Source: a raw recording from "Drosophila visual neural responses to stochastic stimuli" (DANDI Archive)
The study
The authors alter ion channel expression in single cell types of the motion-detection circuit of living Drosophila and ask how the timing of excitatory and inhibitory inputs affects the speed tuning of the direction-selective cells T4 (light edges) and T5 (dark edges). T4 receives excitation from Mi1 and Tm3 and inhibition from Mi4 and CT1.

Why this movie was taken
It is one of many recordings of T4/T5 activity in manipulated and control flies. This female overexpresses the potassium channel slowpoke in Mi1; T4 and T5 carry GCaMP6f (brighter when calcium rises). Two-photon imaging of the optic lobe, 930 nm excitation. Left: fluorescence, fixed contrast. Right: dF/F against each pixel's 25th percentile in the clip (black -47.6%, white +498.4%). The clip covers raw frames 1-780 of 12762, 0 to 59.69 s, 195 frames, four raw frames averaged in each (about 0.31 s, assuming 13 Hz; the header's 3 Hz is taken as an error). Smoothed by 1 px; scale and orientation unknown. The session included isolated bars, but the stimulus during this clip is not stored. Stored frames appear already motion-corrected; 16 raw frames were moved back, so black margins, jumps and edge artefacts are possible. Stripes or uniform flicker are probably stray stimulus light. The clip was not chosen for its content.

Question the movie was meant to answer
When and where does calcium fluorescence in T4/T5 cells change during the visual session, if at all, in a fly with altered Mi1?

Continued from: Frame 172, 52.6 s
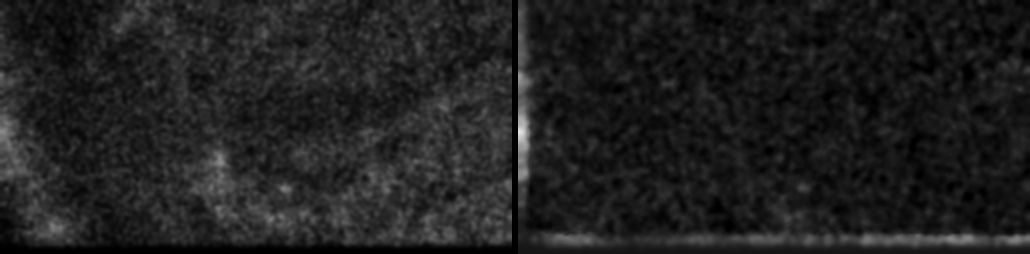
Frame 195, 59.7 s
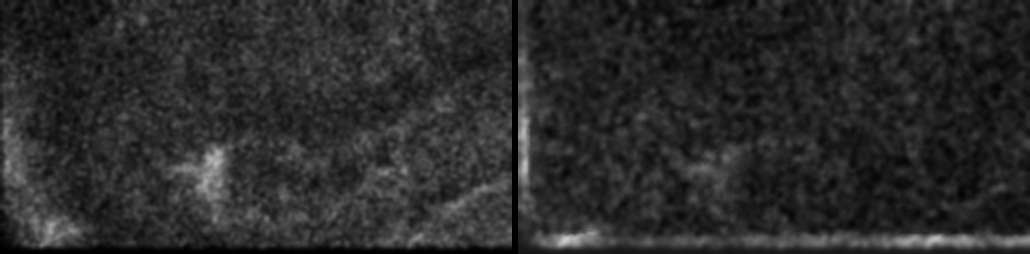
The T4/T5 neuropil rests for about five seconds, then responds weakly again as the clip ends. From 52.6 s only a small spot beyond the elongated patch stays faintly raised, and it is lost by 55.1 s. Thin processes near the tissue margin appear at 57.5 to 57.8 s. At 58.5 to 59.1 s a cluster between the patch and the bands rises, at the same place as the weak response at 9.5 s, along with a site across the neuropil. By 59.7 s this cluster is near baseline, while the patch is brighter, has a side branch as at 11.1 s, and shows modest dF/F.

As at 9 s, the whole field brightens uniformly, probably stray light from a brightening screen, so much of the diffuse increase is not calcium. Each site's rise is weak and no ordered advance is clear. The patch also sharpens as a thin process appears near the tissue margin with little dF/F, so a focus change may contribute.

Across the minute, T4/T5 calcium rises come as four ordered waves, two in each direction, with weaker local responses between and seconds of rest. The waves recur at nearly the same times in other flies, including a control, so they are visually driven. Without stimulus records and matched groups, no difference can be attributed to Mi1 slowpoke.

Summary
T4 and T5 cells detect moving light and dark edges. T4 compares the timing of excitation from Mi1 and Tm3 with inhibition from Mi4 and CT1; extra slowpoke probably shortens Mi1's depolarization. GCaMP6f reports the resulting calcium in T4 and T5 together, so their signals cannot be fully separated here.

Between periods of rest, four calcium waves crossed the neuropil, each in about 2 to 2.5 s. Two, at 11.4-13.8 and 23.4-25.5 s, ran past the elongated patch and away along one strip. Two, at 32.9-35.1 and 45.2-47.7 s, ran the opposite way along a neighbouring row. Columns were probably depolarized in turn, then cleared their calcium. Four other flies, including a Mi1-driver control, were active at nearly the same times, so the waves are almost certainly visual responses. A uniform glow, probably stray stimulus light, rose with the first and third waves and fell with the second and fourth. Light edges driving T4 and then dark edges driving T5 would fit. Weaker responses occurred at 9.2-10.2 and 58.5-59.1 s. Single processes stayed raised for longer near 18-21 and 34.5-38 s.

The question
The movie largely answers when and where. T4/T5 calcium fluorescence changes mainly at 11-14, 21-26, 33-38 and 45-51 s, among the oblique bands, around the elongated patch and near the dark gap. The clearest evidence is the advance from 12.0 to 13.8 s and the opposite advance from 33.2 to 34.8 s, both well inside the tissue with the patch in place. The changes at 0.0 to 2 s are less secure because the brain was shifting, and the patch's brightening at 59.7 s may include a focus change. Straight-edged dark strips near 0, 22-24 and 46 s are blank fill from realigned frames, bright image rims are edge artefacts, and the slow uniform glow is not calcium. The stimulus is not stored, but its timing is shared across flies. A control fly shows comparable waves, so they do not require altered Mi1; one movie per fly cannot show whether slowpoke changes their size or speed tuning.

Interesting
1. Opposite directions used neighbouring rows: the two waves in each direction overlapped each other but hardly overlapped the opposite pair. In other work T4/T5 subtypes with different preferred directions end in separate lobula plate layers (PMC6361130), so the rows are probably two such layers. Confidence is fairly high for the separation, moderate for the anatomy. Test: align with stimulus direction and label single subtypes.

2. The row used by the first two waves flashed briefly when the third began and, more weakly, during the fourth, without carrying the wave. Those cells may have answered an onset or non-preferred motion before inhibition curtailed it. Confidence is moderate. Test: present flashes and moving edges separately, in T4-only and T5-only lines.

3. Some sites stayed raised for seconds: the hooked process, the forked process, the elongated patch after each wave, and the neuropil around the dark gap after the second and fourth. Sustained input or slow calcium clearance could explain this. Confidence is moderate for the hooked process, lower elsewhere because of focus drift. Test: volumetric imaging with a calcium-insensitive marker, plus voltage imaging, in flies with and without Mi1 slowpoke.

